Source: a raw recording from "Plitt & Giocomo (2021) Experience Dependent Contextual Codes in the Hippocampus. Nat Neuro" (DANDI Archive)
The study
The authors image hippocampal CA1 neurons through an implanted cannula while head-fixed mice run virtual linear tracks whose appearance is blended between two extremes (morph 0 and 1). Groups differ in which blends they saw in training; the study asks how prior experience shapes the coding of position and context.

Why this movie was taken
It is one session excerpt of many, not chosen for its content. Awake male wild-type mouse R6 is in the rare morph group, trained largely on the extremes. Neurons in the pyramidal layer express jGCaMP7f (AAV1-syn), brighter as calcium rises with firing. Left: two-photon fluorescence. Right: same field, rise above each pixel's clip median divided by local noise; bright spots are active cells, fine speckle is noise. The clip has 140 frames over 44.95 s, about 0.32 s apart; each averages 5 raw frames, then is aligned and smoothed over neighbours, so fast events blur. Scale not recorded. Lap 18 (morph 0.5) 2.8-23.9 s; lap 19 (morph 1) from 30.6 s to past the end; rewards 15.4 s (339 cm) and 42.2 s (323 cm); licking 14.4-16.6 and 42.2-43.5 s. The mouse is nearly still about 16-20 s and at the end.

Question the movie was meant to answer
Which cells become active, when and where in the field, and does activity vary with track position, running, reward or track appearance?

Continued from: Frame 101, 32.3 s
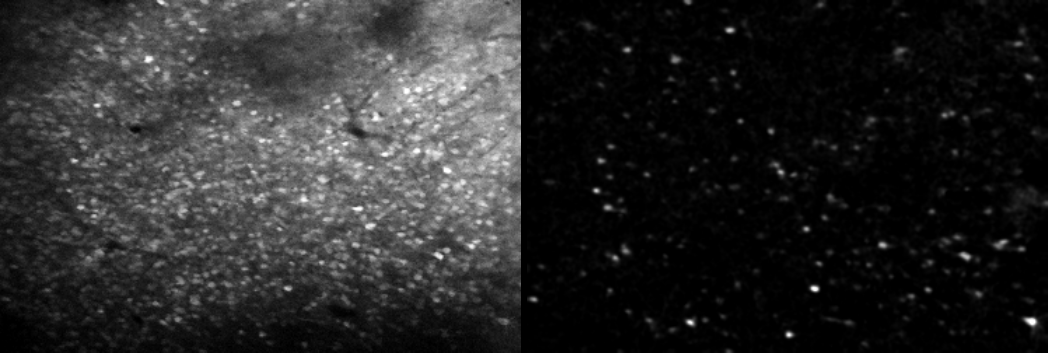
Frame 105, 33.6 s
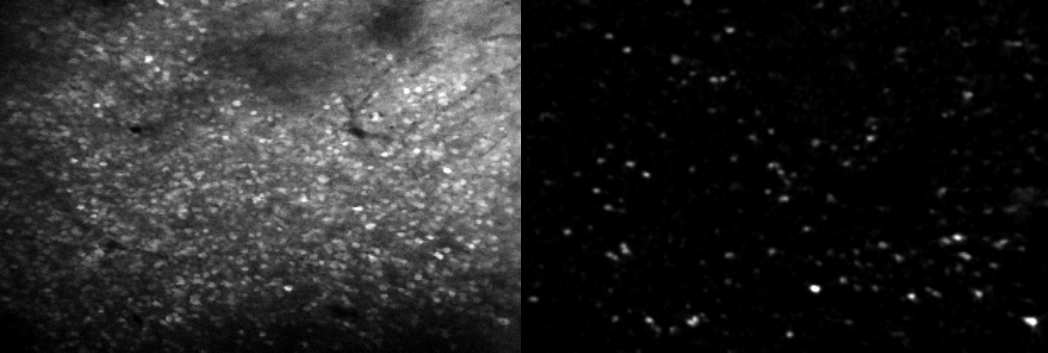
CA1 keeps recruiting a scattered subset 2-3 s into lap 19, adding new candidates for tuning to the early morph 1 track. In the lower band on the branching-vessel side, a faint soma climbs steadily from about 32.7 s to become one of the strongest by 33.3 s. Another, farther down, brightens over the same period, and a soma beside the branching vessel becomes distinct at 33.0 s and keeps strengthening. Across the field, small cells below the small round vessel and along the far lower edge also emerge by about 33.0 s. None of the clear risers had been active over the same stretch of lap 18, so the overlap seen at lap entry is already lapsing; track appearance or drift could explain this.

The edge cell and the strong soma below mid-field stay high, while another soma near the lower edge of the field dims, as do several earlier recruits. These different durations suggest separate tuning or firing patterns rather than one shared lap-start response, although running or internal drift remains possible.

The diffuse glow near the field's edge weakens without a matching loss across the cells, which makes a field-wide focal shift less likely.

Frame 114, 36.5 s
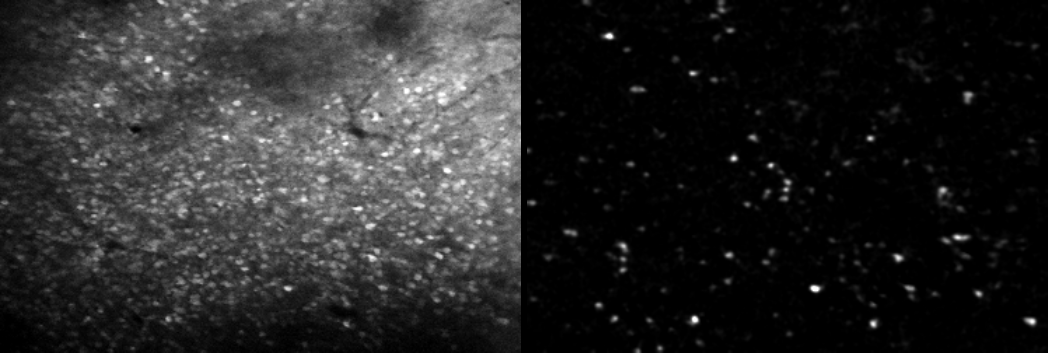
CA1 hands activity from cell to cell 3-6 s into lap 19, which fits different neurons being tuned to successive stretches of the morph 1 track. The clearest exchange is in the lower band on the branching-vessel side: a soma recruited at about 33 s fades steadily as the cell touching it rises from about 34.0 s, and the second leads from about 35.6 s and then holds. A nearby soma climbs to a plateau by 34.6 s. A second set follows: by 35.6 s a cell at the lower edge, one in mid-field and one far above the small round vessel are distinct or brighter, and all are strong by 36.5 s.

This resembles the neighbour handover in lap 18, but with other cells: none of the 24 clear risers had been active over the same stretch of lap 18, and the lower-edge cell had fired there only near that lap's end. Remapping with track appearance could do this; internal drift could too.

The edge cell and the strong soma below mid-field dim only slightly, so their activity is broader or their calcium clears slowly. A hooked profile wider than a soma builds steadily from 34.9 s, probably a neuron with a process or overlapping cells.

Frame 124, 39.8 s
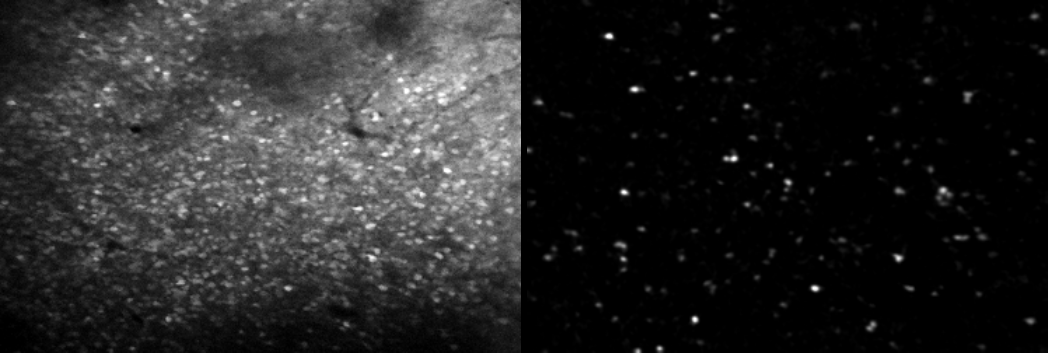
CA1 continues its staggered, partial handover 6-9 s into lap 19, still short of the reward zone. Between the small round vessel and mid-field, a bright soma holds while the cell touching it emerges at about 37.5-38.2 s and stays clear. Below the same vessel, a faint soma climbs from about 37.2 s and becomes one of the strongest by 39.8 s. An elongated soma or touching pair above the vessel brightens more gradually to a plateau by about 38.8 s, and below the branching vessel a soma becomes distinct by 38.8 s.

These candidates for mid-track tuning rise well before licking or reward (42.2 s), so neither can have started them; anticipation, running or internal drift could. Of 16 clear risers, only two had been active over the same stretch of lap 18, no more than chance, so the two laps use largely different cells here.

Meanwhile two of the mid-field trio, the edge cell and the elongated body fade, fitting reduced firing and calcium clearance. The hooked profile also dims while a soma just below it brightens and then weakens, so at least these adjoining signals follow separate time courses. The active count slips from about 43 at 37.8 s to 30 at 39.8 s, so there is no approach surge yet.

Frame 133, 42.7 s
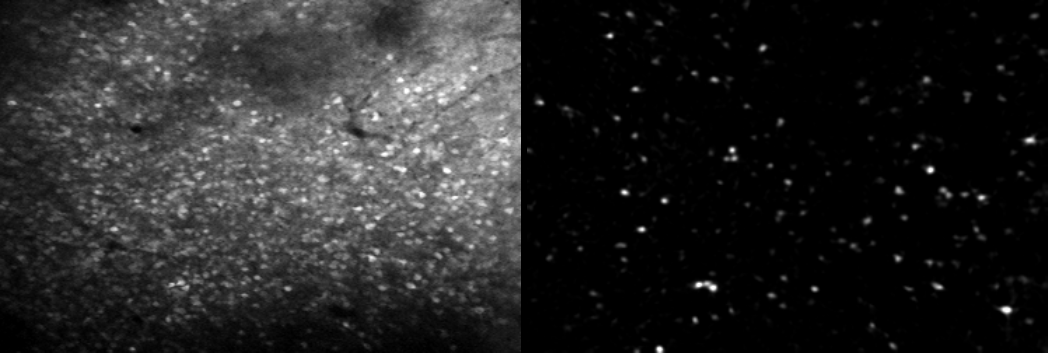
CA1 recruits a scattered subset as the mouse nears reward on lap 19, but without the surge of lap 18: clearly active profiles rise only from about 30 at 39.8 s to 43 at 42.7 s, against 48 to 72 on the earlier approach. On the branching-vessel side, a faint soma above the hooked profile brightens by 40.7 s and is among the strongest by 41.4 s, when a soma beside that profile is also strong. A cell at the field's edge and a compact cluster far below the small round vessel emerge by 41.4 s and keep building.

These rises precede licking and reward (both 42.2 s), so consumption cannot start them; reward-zone position, anticipation or slowing could. Mostly different cells take part: of 24 rising before reward, four had risen on the lap 18 approach, against about two expected by chance. Similar slowing on both laps therefore does not recruit one fixed approach ensemble, though track appearance and drift cannot be separated.

Between 42.0 and 42.7 s, a faint edge cell low in the field jumps sharply, and a soma below the small round vessel strengthens. Licking or reward could drive these, as could position.

The touching cells near mid-field and several earlier recruits dim, fitting reduced firing and calcium clearance.

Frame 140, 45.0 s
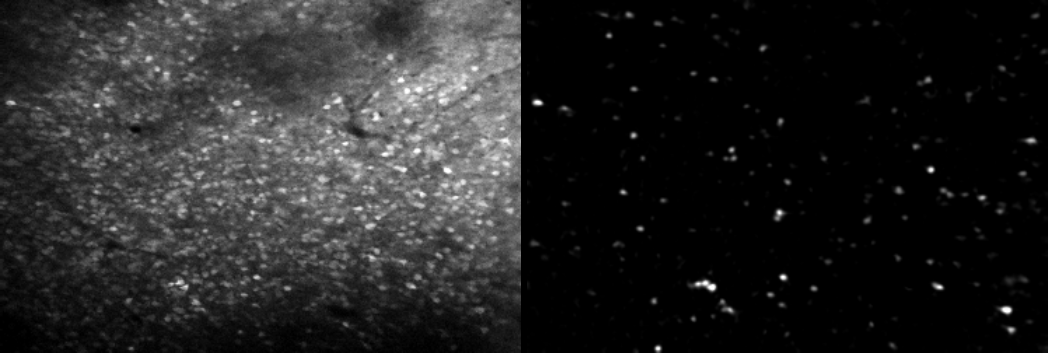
CA1 answers lap 19's reward and stopping with a modest exchange of cells, and some of the newcomers are those that rose in lap 18's pause. No field-wide surge follows; the active total stays near 36-43. Three compact somata between the small round vessel and mid-field dim through 45.0 s, as do several near the branching vessel, fitting calcium clearance after firing slows. The compact cluster far below the small round vessel stays high, outlasting licking.

At mid-field, a touching pair, faint at 42.7 s, builds from 43.3 s and is strong by 44.0 s; a cell at the field's edge beyond the small round vessel strengthens similarly. A soma below mid-field climbs mainly from 44.0-44.3 s, after licking ends at 43.5 s, when an irregular, perhaps process-bearing profile below the cluster also sharpens.

Of 11 clear risers, five, including one at the mid-field pair and the soma below mid-field, also rose after reward on lap 18, against one or two expected by chance. That favours a response to stopping, reward or the reward site that spans both morphs for these few cells. The tissue warps slightly in the same way at both stops, but on lap 18 these cells stayed bright after it relaxed, so movement is an unlikely cause.

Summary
CA1 codes sparsely: its pyramidal cells combine CA3 and entorhinal input and, in other work, often fire within place fields. Here jGCaMP7f calcium rose in a small, scattered, constantly changing subset, about 20-70 clearly active profiles at a time. Turnover was already under way before lap 18 (0-2.8 s), and the active set shrank to about 21 just after entry (4.9 s). During that morph 0.5 lap it grew as the mouse slowed, to about 54 (11.3 s), with local exchanges between adjacent somata, then surged to 72 on approach to reward (13.9 s). After reward much of that cohort dimmed, yet other cells rose while the mouse was nearly still, to about 61 (19.4 s). The set shrank as running resumed, and a second wave spanned lap exit (23.6-24.9 s). Before and just after entry to lap 19, part of the ensemble from the lap 18 entry returned (26.8-32.3 s). Farther along morph 1, mostly different cells followed in staggered order (32.3-39.8 s). The approach brought no comparable surge (30 to 43 by 42.7 s). At the final stop a few cells from the earlier pause rose again (43.3-45.0 s). Gradual declines fit calcium clearance after firing slows.

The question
Partly. The movie shows when and where cells become active: scattered subsets across the layer, often conspicuous in the lower band. Three comparisons between laps are possible. Around track entry, 14 cells rose on both laps (0.3-4.5 and 27.2-32.5 s; 4.5 expected by chance), so this ensemble does not depend on the morph. Over the rest of the track, up to the reward zone, overlap was no more than chance: 4 of 24 approach risers on lap 19 had risen on lap 18's approach (2.3 expected). After reward, 5 of 11 risers matched lap 18 (1.5 expected), suggesting a small group tied to stopping, reward or its site. Consumption cannot start the approach recruitment (12.9-13.9 and 40.7-41.4 s); position, anticipation or slowing could. Activity during stillness (17-20 s) shows running is not required. The divergence along the track fits an effect of track appearance, but each morph has one lap, so drift, speed and motivation are not excluded.

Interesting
1. The entry ensemble returns about 28 s later (0.3-4.5 and 27.2-32.5 s), starting before either track appears. It may encode the between-lap stretch, the track start or fast running. The repeat is clear, and another clip of this mouse shows one too; the cause is unknown. Varying the between-lap delay and speed would separate these.

2. Adjacent somata exchange activity (7.4-8.7 and 34.0-35.6 s). Nearby cells may have different inputs, or inhibition may separate them. The exchanges are fairly clear; their cause is unknown. Unmixed single-cell traces over many laps would test whether their order repeats; silencing one neighbour could test for suppression.

3. Cells rise over about a second and stay bright during stillness, one near the small round vessel beyond 21 s, and a few rise again at the next stop. This could reflect rest-active cells, repeated ripple-related firing, coding of the stopping place or a delayed reward response. The rises are clear, the repeat rests on five cells, and the mechanism is a guess. Field recordings with unrewarded stops would help separate these.

